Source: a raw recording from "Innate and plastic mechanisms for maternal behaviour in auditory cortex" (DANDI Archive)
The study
Mouse pups away from the nest emit ultrasonic distress calls, and virgin females can learn to retrieve them while living with a mother and litter. The authors image calcium in excitatory or inhibitory neurons of the auditory cortex of female mice during tones, pup calls and calls morphed in speed, and ask how much of the sensitivity to calls is innate and how experience and oxytocin shape it.

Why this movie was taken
It is one of many recordings, made at baseline, at first retrieval and 24 h later. This co-housed virgin (C57BL/6), tested every 12 h, had just begun to retrieve. Prototypical calls, with the most common interval between syllables, were played; sound times are not stored. Single grey panel, two-photon imaging in vivo of an unnamed calcium indicator in inhibitory neurons; brighter means more calcium. About 0.26 s per frame, 58.62 s, cut from raw frames 355-588 of 1220. A 5-frame (1.3 s) running mean and slight smoothing blur fast events; flickering grain is photon noise. Motion and bleaching are uncorrected, contrast is fixed, scale is unknown, and the view may be rotated or mirrored. The clip was not chosen for its content and may be uneventful.

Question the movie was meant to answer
Do inhibitory neurons change their calcium signal while prototypical pup calls are played at this stage, and if so which cells and how?

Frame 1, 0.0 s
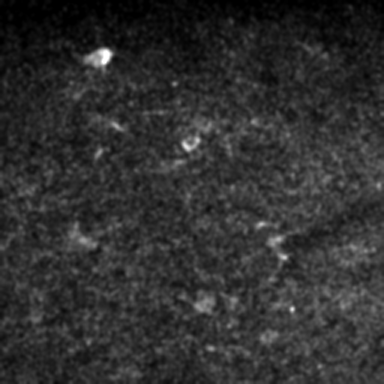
Inhibitory neurons in the auditory cortex of a virgin female that has just begun retrieving pups make up this network, and they appear to be at a low or steady calcium level, though one frame cannot separate activity from resting brightness. These GABA-releasing cells normally receive sound-driven excitation from thalamus and neighbouring pyramidal cells, and they shape when and how strongly those pyramidal cells fire. Spikes open voltage-gated calcium channels, and the indicator brightens as calcium enters. Uptake and extrusion then clear the calcium over hundreds of milliseconds or more, so the signal reports recent firing, not single spikes.

Labelled somata are sparse, as expected for a minority cell class. One compact soma near the dark edge of the field is far brighter than the rest, either from high calcium or from heavy indicator expression. A second forms a ring, its cytoplasm lit around a dark nucleus, which suggests a healthy cell that still excludes the indicator from its nucleus. Dimmer somata and short stretches of neurite, some beside a dark band that is probably a vessel's shadow, lie in faint neuropil. The test is whether any cell rises above this level, and whether rises recur or are shared, as prototypical calls play.

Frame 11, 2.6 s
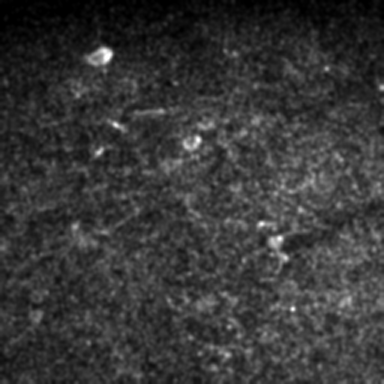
No inhibitory neuron shows a clear somatic calcium transient yet; much of the change fits brain tissue moving slightly through the focal plane. The soma beside the probable vessel brightens within about half a second and stays raised, which could be calcium entering during a burst of firing. But its outline also fills out from a partial patch to a rounded body with processes, while a dim soma deeper in the field fades. Breathing or small body movements probably shift the cortex in depth.

From about 2 s the neuropil near the vessel gains roughly a quarter in brightness, and short neurites near the ringed neuron brighten in place. Calcium entering dendrites and axons would do this without any change of depth. The ringed neuron rises by about a third up to 1.5 s and then largely falls back, too little to separate from movement. The brightest soma now shows a darker centre inside a lit rim, so it too probably excludes indicator from its nucleus, and its brightness looks more like heavy expression than a transient.

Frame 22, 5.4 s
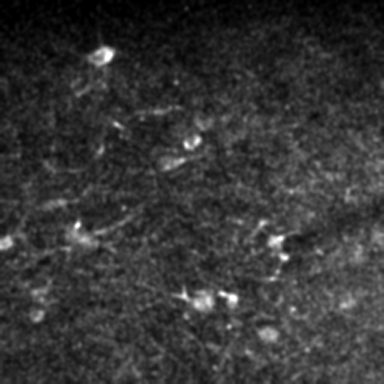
Thin dendrites near the ringed neuron brighten in place together with the neuropil around 3 to 4 s and fade by about 5 s, a candidate for calcium entering and then clearing from one or more dendritic trees. They gain roughly two thirds in brightness where they already lay, so a new depth is not needed to explain them, though it could contribute.

Several inhibitory somata then rise together from about 4.4 s. The clearest are two neighbouring cells in the deeper half of the field, presumed to lie farther from the dark edge: barely above neuropil at 4.1 s, they stand out strongly by 5.4 s. A round soma nearby, a branching one across the field and one at the field's margin also rise. The smoothing would stretch an abrupt onset into such a ramp.

The tissue also moved: the vessel-side cell's processes change shape as its soma dims and recovers. The brightest and ringed neurons barely change, so overall brightness did not increase. Pup calls could drive such co-activation, as could movement or arousal, which recruits some cortical interneurons in other studies. A decline while the same outlines stay visible would favour calcium.

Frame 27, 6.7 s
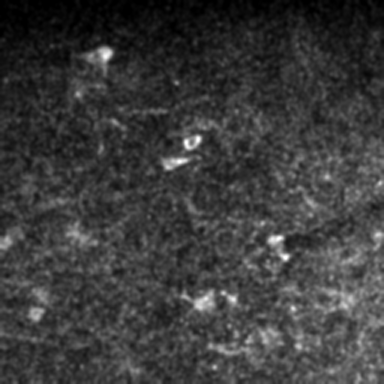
The optical section is probably moving to another depth through these inhibitory neurons, so the shared rise I flagged at 5.4 s now looks mostly like tissue motion rather than synchronous firing. The cells lose their outlines as they dim, which fails the test for a calcium decline. The branching neuron fades together with its long process, and the round soma broadens, shows a darker centre near 6.4 s and then breaks up into grain. The brightest neuron loses its dark-centred rim and shows a new process, while fresh neurite stretches appear elsewhere.

The two neighbouring deeper neurons step up at 5.4 s and drop back between 6.4 and 6.7 s. That plateau is as long as the averaging window, so much of it probably comes from one very bright raw frame lasting about 0.26 s. Somatic calcium would not usually clear so fast; a brief jerk of the tissue fits better. Some extra brightness remains afterwards, so a slower calcium rise beneath it is possible. The spindle-shaped neuron beside the ringed one sharpens and brightens strongly while the ring becomes more complete, again consistent with a better-centred section. No call response can be assigned here.

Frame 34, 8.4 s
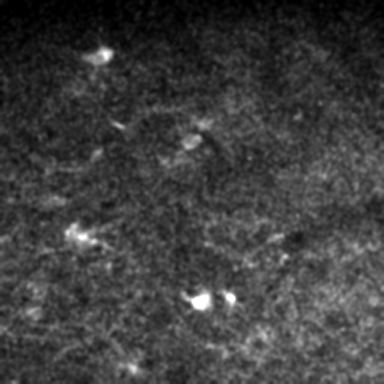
The two neighbouring deeper neurons brighten sharply together, the strongest candidate yet for a calcium rise, but the tissue moves at the same moment. Both dim until about 7.7 s, recover slightly, then jump to display saturation between 8.2 and 8.4 s. Such a step despite the running mean implies a much larger change in the underlying frames. Their positions and the larger cell's process persist, as a firing burst would allow.

The branching neuron starts brightening by 8.2 s and joins them, while a small body near the field's margin also gains. Meanwhile the ringed neuron fills in and dims, the spindle-shaped one nearly vanishes, and the vessel-side processes, sharp at 7.7–7.9 s, fade. Opposite changes across cells fit a depth shift.

These three cells also rose together around 5.4 s. Recurrence could mean shared drive, from calls or arousal, or the brain returning to the same depth, perhaps after body movement. Their decay should help distinguish these.

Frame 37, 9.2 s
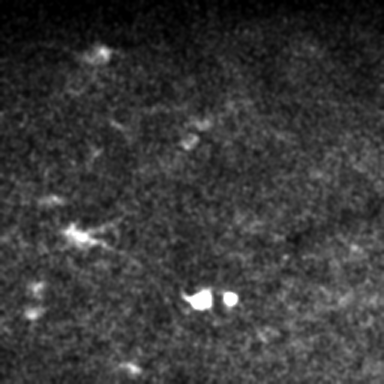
The two neighbouring deeper neurons hold or increase their high signal, so the decay that would favour calcium clearance has not begun. The larger one stays at display saturation with its process in place, hiding its peak, while the smaller one's saturated area widens into a round body by 9.0 s and then levels off. Either calcium is still high from sustained firing, or both somata now lie closer to the centre of the optical section. The running mean could turn one rapid change into this roughly one-second climb.

The branching neuron brightens steadily and its forked processes become clearer, which calcium filling the dendrites or better focus could produce. Two small bodies beyond it also sharpen. Yet the brightest neuron near the dark edge dims, and thin neurites and deeper neuropil fade, so the brain has probably settled at a different depth. Motion and firing may coincide, since arousal or movement can drive both, but no call response can be assigned.

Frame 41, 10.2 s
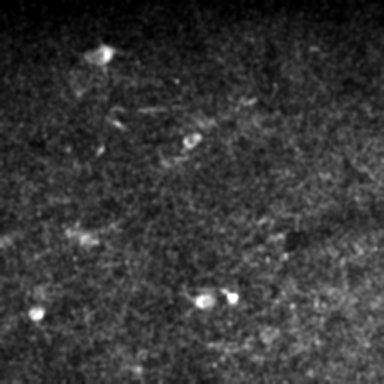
The two neighbouring deeper neurons start to lose their high signal, probably through a change of depth and some calcium clearance together. Both stay saturated until about 9.7 s and then dim. The larger soma seems to shrink, but a cell falling out of display saturation would look smaller without changing shape. The tissue around them now resembles that near 7.5 s, yet both are clearly brighter than they were then, the smaller about twofold, so depth alone does not account easily for their level.

The round marginal soma follows a different course: it brightens about threefold between 8.4 and 10.2 s and is still climbing as the pair dims. A delayed calcium rise in that cell would do this, although its outline also becomes rounder.

Movement is still evident. The branching neuron fades from about 9.5 s and loses its long process, and the small body beside it disappears. Over the same second the ringed neuron's rim closes around its dark nucleus, thin neurites sharpen and a dark, probably vascular, gap becomes clearer. Firing and a depth excursion probably overlap here, and no call response can be assigned.

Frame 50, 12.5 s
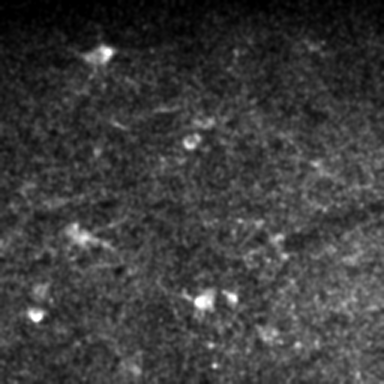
The two neighbouring deeper neurons brighten for a third time, but the tissue has also returned to the section seen at 8.4–9.2 s, so the rise is tied to depth at least in part. Dimmest near 10.8 s, both climb in the same frames, peak near 11.8 s and dim by 12.5 s. The branching neuron brightens and regains its forked processes over the same second and keeps them sharp at 12.5 s. These cells may simply lie at that depth, or firing may accompany the movement that brings it into view.

The round marginal soma behaves differently. It dips less, then climbs until 12.5 s, reaching its highest level while the pair is already falling. A calcium rise in that cell, delayed against the others, would explain this better than a single shared shift, though cells at slightly different depths could also peak in turn.

The rises near 6, 9 and 12 s are roughly 3 s apart, which could reflect repeated sound presentations or rhythmic body movement; without sound times, neither can be assigned. The ringed neuron stays nearly steady, and the brightest neuron dips and recovers as the section changes.

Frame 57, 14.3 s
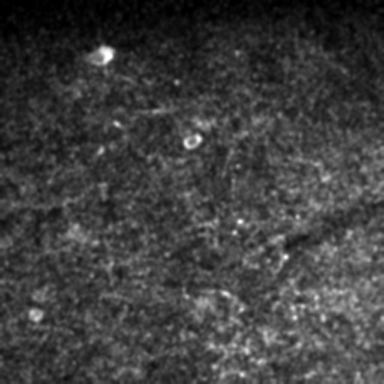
Several inhibitory neurons lose signal together over about two seconds, through calcium clearance, a change of depth or both. The larger of the two neighbouring deeper somata falls steadily to a faint patch by 14.3 s, and the branching neuron loses its fork and fades, so the sharp fork at 12.5 s does not argue for clearance. The smaller cell gives way to a thin, beaded arc of neurite, but that process was already visible beside it near 7–8 s, so it may only be revealed as the bright soma dims.

The round marginal soma fades by about two fifths while keeping its place and compact outline, as clearing calcium would allow. Its slow, smooth decline is the better candidate here.

Depth is changing as well. The ringed neuron's rim closes around its nucleus, a process sharpens beside the vessel, whose dark gap deepens, and fine neurites and puncta emerge in the deeper neuropil. The ring also became more complete as the pair dimmed near 6.7 and 10.2 s, suggesting repeated shifts between similar depths. No call response can be assigned.

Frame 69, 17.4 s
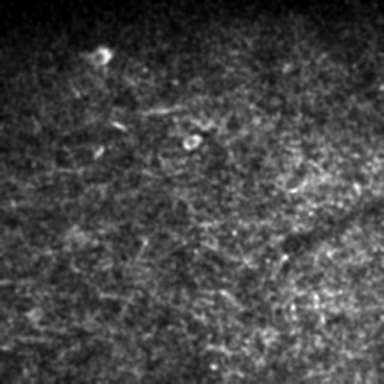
The inhibitory somata stay largely quiet while the neuropil rises twice. The two neighbouring deeper cells do not rise again, so the roughly 3 s spacing I noted earlier does not continue through 14 and 17 s. The larger soma regains only a faint patch near 15.4 s and is lost in the neuropil by 17.4 s, while a thin process remains where the smaller one was. With both somata poorly sectioned, their silence cannot be read as absence of firing. The round marginal soma keeps fading from 14.3 s and is close to its starting level by about 16 s, completing a smooth decline.

Neuropil across the field is bright near 14.6 s, dips by 16.5 s and climbs again by 17.4 s as a curved process appears above the vessel. The structures lit at 17.4 s closely resemble those at 14.3–15 s, and two short dendrites near the ringed neuron brighten in place. The same axons and dendrites could be taking up calcium again, or the tissue could have returned to one depth. The brightest neuron opens into a rim around its dark nucleus; the ringed neuron stays steady, giving no sign of a call response.

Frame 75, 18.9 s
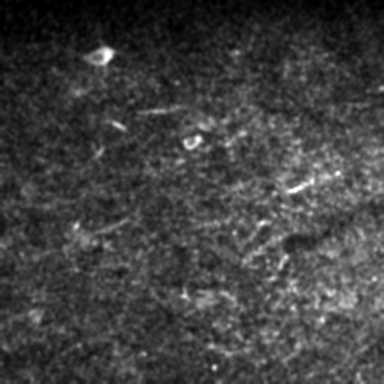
The labelled neuropil reaches its brightest level of the clip so far and then fades, a candidate for calcium entering and clearing from many axons and dendrites at once. It peaks near 17.9 s, about a third above its level at 16.5 s, on both sides of the vessel and across the field. Three short dendrites near the ringed neuron also brighten in place, by roughly half to twofold, and dim again by 18.9 s. They keep their positions, so rising and clearing calcium is a good explanation for them, though sharper sectioning could add to it.

The section changes as the signal falls. The short curved process above the vessel becomes a long, straight, partly beaded neurite by 18.4 s, and two thin processes emerge beside the vessel's darkening end as upright puncta beyond it fade. The brightest neuron changes from a round rim to a spindle with a tapering process, its nucleus still dark. The ringed neuron shows no matching rise, so the somata here did not share the neuropil event. Sound, arousal or movement could all engage so many processes together, and no call response can be assigned.

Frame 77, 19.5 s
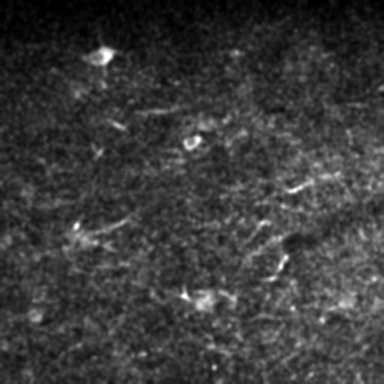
The tissue is probably drifting back toward the depth that shows the previously co-brightening neurons, so their modest joint rise is weak evidence for firing. The branching neuron brightens at its body and along its long process. A deep soma, probably the larger of the pair, gains a compact core while a pointed process beside it sharpens, and the small marginal soma becomes rounder. All of this builds gradually through 19.2 s, and the running mean could stretch a faster onset.

Calcium entering these cells would look similar, but other structures change with them: separate fragments below the vessel's dark end join into one continuous bent neurite, the beaded neurite above the vessel dims, and the neuropil on both sides keeps fading. Opposite changes again favour a shift in section, although neuropil calcium could be clearing too. The ringed neuron stays steady and the brightest changes little, so no shared network response is evident. Whether the deep soma later dims with its outline intact is the useful test.

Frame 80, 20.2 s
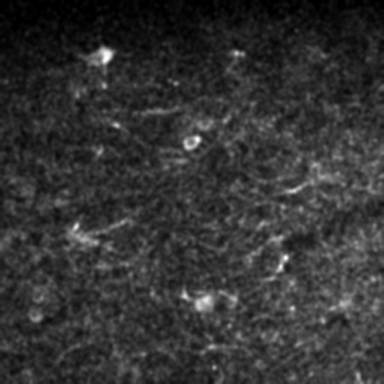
The labelled neuropil around the probable vessel keeps losing signal, and a slow drift in depth still explains this better than calcium clearance alone. The bent neurite below the vessel's dark end and the process beside that end hold their positions as they dim, as clearing calcium would allow. But the short curved process nearby almost vanishes, the neurite above the vessel blurs at its far end, and new curved neurites appear in the deepest tissue.

The deep soma does not dim, so the test I set is still open; it gains a rounder, clearer outline with little extra brightness, which suggests better sectioning rather than a burst. The branching neuron's fork sharpens, one marginal cell shows a faint ring, and the brightest neuron's dark nucleus fills in. The ringed neuron's rim also closes, though earlier it closed as the deep pair faded, so the tissue is probably not just shuttling between two depths. No call response can be assigned.

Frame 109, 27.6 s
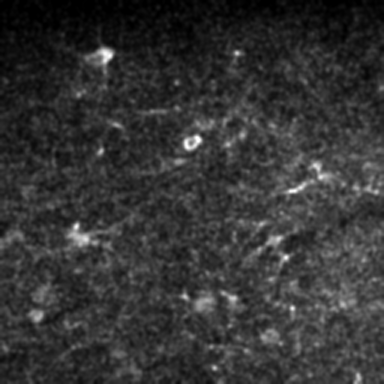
The ringed neuron gives the clearest candidate calcium rise so far. It brightens gradually from about 24.3 s, reaches roughly 60% above its level at 20 s between 25.6 and 26.6 s, and is still raised at 27.6 s, with its ring form and position kept. The brightest neuron changes little and the tissue around it resembles that near 20–22 s, when the ring was much dimmer, so depth alone explains this poorly. Firing in this cell is plausible.

The round marginal soma rises near 22 s and again near 25 s, then dims as the ring peaks, and the branching neuron climbs from about 24 s. The deep pair is brightest near 26.4 s, which supports my identification of the deep soma and its smaller neighbour. Their extra brightness, and part of the branching neuron's and ring's, lasts no longer than the averaging window. It therefore probably comes from a single raw frame, as a tissue jerk would produce, on top of the slower rises. By 27.6 s the deep soma has also blurred.

Near the vessel, a small bright spot comes and goes twice, and the neurite above gains a kinked branch, so the section still shifts. No call response can be assigned.

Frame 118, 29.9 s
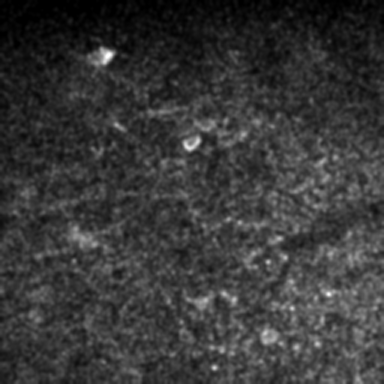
The cortex shifts to a distinctly different depth, mainly between about 28.7 and 29.7 s, while two inhibitory neurons change in ways that calcium could also explain. The ringed neuron continues to dim, losing about 30% between 27.6 and 29.9 s with its outline little changed until its rim opens into a cup. That is the slow decline expected after the rise near 26 s, although the new section may exaggerate it.

The round soma in the deepest tissue, beyond the vessel, brightens by about a half between 28.4 and 29.7 s in the same place and with a similar outline. Modest calcium entry or better sectioning would both do this. Neuropil beyond the vessel brightens at the same time, as it did near 17 s, but new puncta appear with it.

The depth change is clear elsewhere. The branching neuron, already fading by 28.2 s, blurs into a diffuse patch. The neurite above the vessel breaks into fragments by 29.2 s and is nearly lost, the process and bright spot at the vessel's end shrink, and the vessel's dark band becomes longer and more continuous. The deep soma shrinks to an angular remnant. No call response can be assigned.

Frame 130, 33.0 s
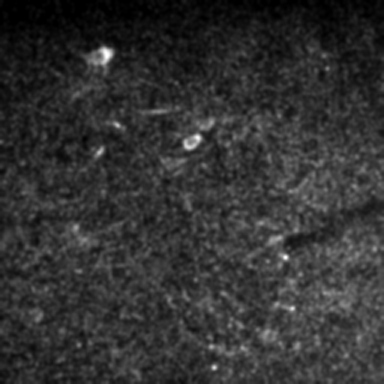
The cortex keeps drifting slowly in depth, so the fading of several inhibitory neurons is at least partly loss of section. The angular remnant of the deep soma and its neighbouring process break up by about 31.5 s. The round soma in the deepest tissue dims from about 30.5 s in place, its outline growing ragged but no smaller; calcium clearing after a modest rise would do this as well as poorer sectioning. The surrounding neuropil peaks near 30.5 s and dims too, but its puncta disappear or are replaced, so calcium clearing alone would not explain it.

Other cells sharpen meanwhile. The ringed neuron's cup closes around its nucleus by about 32 s, the brightest neuron regains a dark centre and shows fine processes, and a dim, roughly triangular body emerges beside the ringed cell. The vessel's end darkens and a nearby punctum brightens, possibly a neurite cut end-on. Ring closure, loss of the deep soma and a darker vessel also coincided near 14.3 s, which supports a return to a similar depth. No call response can be assigned.

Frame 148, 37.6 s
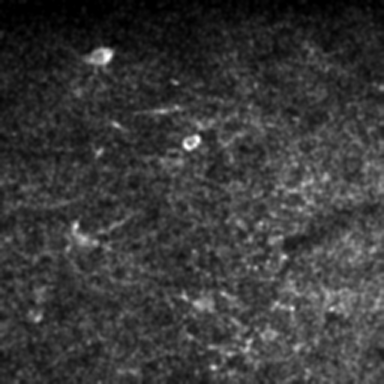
Labelled neuropil and several inhibitory neurons brighten together from about 36 s, a broad candidate calcium rise, although steadier tissue or a new depth could also produce it. Between 33.8 and 35.3 s, most cells and neurites soften and the ringed neuron dims, probably because movement smeared the averaged frames. The ring then closes into a bright rim by 36.9 s. The branching neuron regains its bright body and long process by 37.6 s, and a small marginal soma strengthens.

Neuropil on both sides of the vessel also brightens, mostly after 36.9 s, as calcium entering axons and dendrites would allow. But a cluster of puncta appears beside the vessel's end at 36.1 s, and the triangular body near the ring loses its shape, so the section has changed too. The deep soma returns only as a diffuse patch, from about 34.6 s.

Because the ring now closes while the deep soma and branching neuron strengthen, the opposite pattern I used at 14.3 and 33.0 s is not a reliable depth marker. No call response can be assigned.

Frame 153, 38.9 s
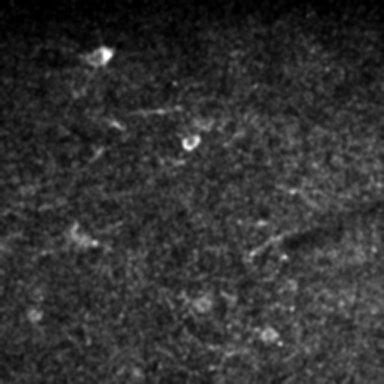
The labelled neuropil around the vessel loses the signal it gained near 36–37 s, but another shift in depth accompanies the fall, so the broad calcium candidate is weakened. The neuropil stays bright until about 38.1 s, then dims steadily on both sides of the vessel, as calcium clearing from axons and dendrites would allow. Over the same interval, a long neurite emerges along the vessel's end from 38.4 s and sharpens, replacing most of the puncta clustered there, and the vessel's dark band stands out more clearly.

The somata disagree too. A round cell in the deepest tissue and the small marginal soma become compact and better outlined, while the branching neuron dims and loses most of its long process. The deep soma gains a rounder outline without brightening, and the ringed neuron's rim opens. A similar neuropil rise and fall around 17–19 s also ended with processes appearing at the vessel's end, so the tissue may be repeating a depth excursion. No call response can be assigned.

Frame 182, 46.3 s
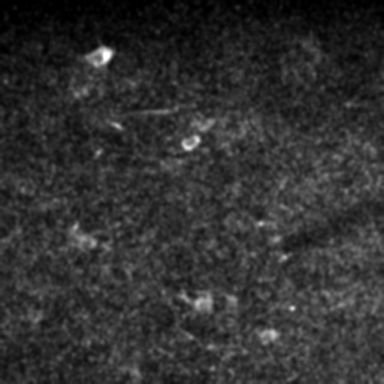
The round neuron in the deepest tissue gives one of the cleaner candidates so far for a calcium rise. It brightens between 38.9 and 40.2 s, then dims over about two seconds in nearly the same place with a similar outline, as firing followed by calcium clearance would produce. The deep soma nearby changes less, so any response is not shared. Better sectioning remains possible, because the neurite at the vessel's end becomes a forked structure by 40.2 s and then fades.

Neuropil across the field then brightens by about 30% between 41 and 43.8 s and fades by 45 s. Within this rise a long neurite in the deepest tissue flares near 43.8 s along a path that was already faintly visible, as calcium entering a dendrite would do. Processes below the brightest neuron also strengthen, then fade. Because the round soma loses its outline and later regains it, a brief depth excursion may contribute; widespread activity in axons and dendrites is an equally good reading.

By 46.3 s the deep soma has a brighter core. The ringed neuron, slightly raised at first, stays nearly steady, and no call response can be assigned.

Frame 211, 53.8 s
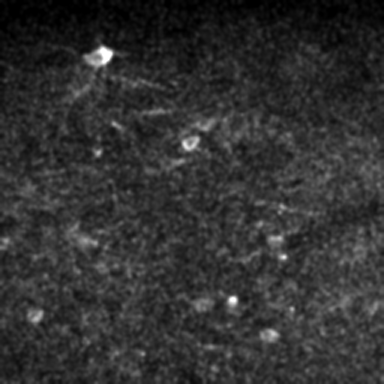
The round neuron in the deepest tissue brightens again by about 47.6 s and then fades to a faint patch by 51.2 s. It stays in place, as calcium clearing after a burst of firing would allow, and this is its second such course after the rise near 39–40 s. The case is weaker this time, because the branching neuron and the deep soma fade with it, so all three could have left the section together.

A different group rises at the end. The brightest neuron dips near 50 s, recovers and then climbs from about 52 s to roughly 30% above its usual level by 53.5 s, with its outline and dark nucleus kept. The marginal soma about doubles over the same seconds, and the smaller cell of the deep pair brightens from 51.7 s while the larger stays dull and the ringed neuron changes little. All three were clearly dimmer near 45 s in similar-looking tissue, so a shared calcium rise is plausible, though new neurites below the brightest neuron show some change of depth. The smaller cell's abrupt step to a very bright spot at 53.5 s goes beyond this slow rise; brief tissue motion could explain the step. No call response can be assigned.

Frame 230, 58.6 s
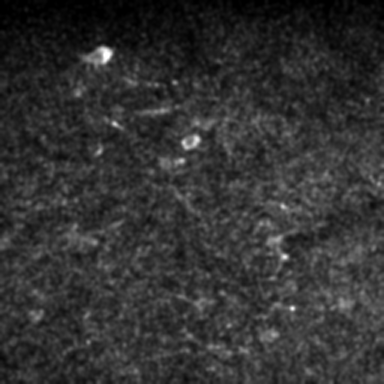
The round neuron in the deepest tissue goes through a third rise and fall, remaining a good candidate for firing, though still unproven. It brightens in place to about 56.3 s while its neighbours behave differently, then dims between 57.1 and 57.9 s, as calcium clearance could explain. But it becomes a ragged patch as long, thin neurites appear beside it, so loss of section probably contributes.

The brightest neuron falls back over about 1.5 s from its peak near 53.5–54 s to a steady level, and the marginal soma fades over a similar time, as clearing calcium would allow. The smaller cell of the deep pair loses its very bright spot in one step before 55 s. The spot lasted no longer than the averaging window, so it probably came from a single raw frame of about 0.26 s, too brief for a somatic calcium transient.

The vessel-side cell brightens with its process near 55 s, then fades; it looked much like this in the opening seconds, which favours a return to a similar depth. The ringed neuron's rim closes. Some rises are hard to explain by depth alone, but none is fully separable from motion. Without sound times, call responses are neither shown nor excluded.

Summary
Inhibitory neurons of the auditory cortex receive sound-driven excitation and release GABA onto pyramidal cells. Calcium enters as they spike and clears more slowly, so brightness follows recent firing. Here that signal mixes with brain motion, which carries cells into and out of the optical section. Two neighbouring deeper neurons brightened near 5–6, 8–9.7 and 11–12 s, with a branching neuron. At 9.2 s the pair saturated the display, but the ringed neuron had dimmed by over a third, and the section seen at 8.4–9.2 s returned near 11–12 s. A marginal soma peaked later, near 10 and 12.5 s, and faded smoothly. The ringed neuron rose about 60% near 26 s and declined over three seconds. A round neuron in the deepest tissue rose near 40, 48 and 56 s, after smaller rises near 6, 26 and 30 s. Near 53.5 s the brightest neuron, marginal soma and smaller pair cell rose together. Neuropil brightened across the field repeatedly, most near 18 s, when dendrites beside the ringed neuron lit up in place. The opening section partly returned by 58.6 s.

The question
Some inhibitory neurons probably change their calcium during this recording, but the movie cannot say whether pup calls cause it. The better candidates are the ringed neuron near 26 s, the round deep neuron's three later rises, and the brightest and marginal neurons near 53.5 s: each was dimmer in frames whose surroundings looked most alike. The match is approximate, so depth is not excluded. The pair's largest rises stay tied to depth, and several abrupt plateaus probably reflect one raw frame. Axial motion of a few microns affects boutons more than somata (PMC7318612), so neuropil is especially uncertain. In another clip of this field, from the same stage, the pair and round neuron also brightened and faded over seconds, with some section change. Saturation hides peaks, sound times are missing, and one recording cannot show an effect of retrieval experience.

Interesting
1. The pair and branching neuron rose about every 3 s between 5 and 12 s, then stopped; they also rose together in the other clip. Rhythmic body movement, arousal or shared sound drive could do this. Motion is likely, added firing plausible. Test: record sound times, locomotion and pupil, and image several planes with a calcium-insensitive second fluorophore.

2. The round deep neuron's three largest rises were roughly 8 s apart and partly independent of its neighbours. It might respond to calls or fire spontaneously. Confidence is low with three events. Test: align its signal to call onsets, compare with silent trials, and confirm spiking with targeted recording.

3. Neuropil brightened across the field about every 3–8 s up to 44 s, sometimes with dendrites in place. In the other clip the same dendrites flared strongly and faded over seconds, so calcium is a real possibility. Inhibitory axons and dendrites could share a brain-state signal; movement engages a disinhibitory circuit in auditory cortex (PMC6751373). Depth shifts remain an alternative. Test: relate neuropil calcium to movement after volumetric motion correction, using a red vascular dye to track depth.

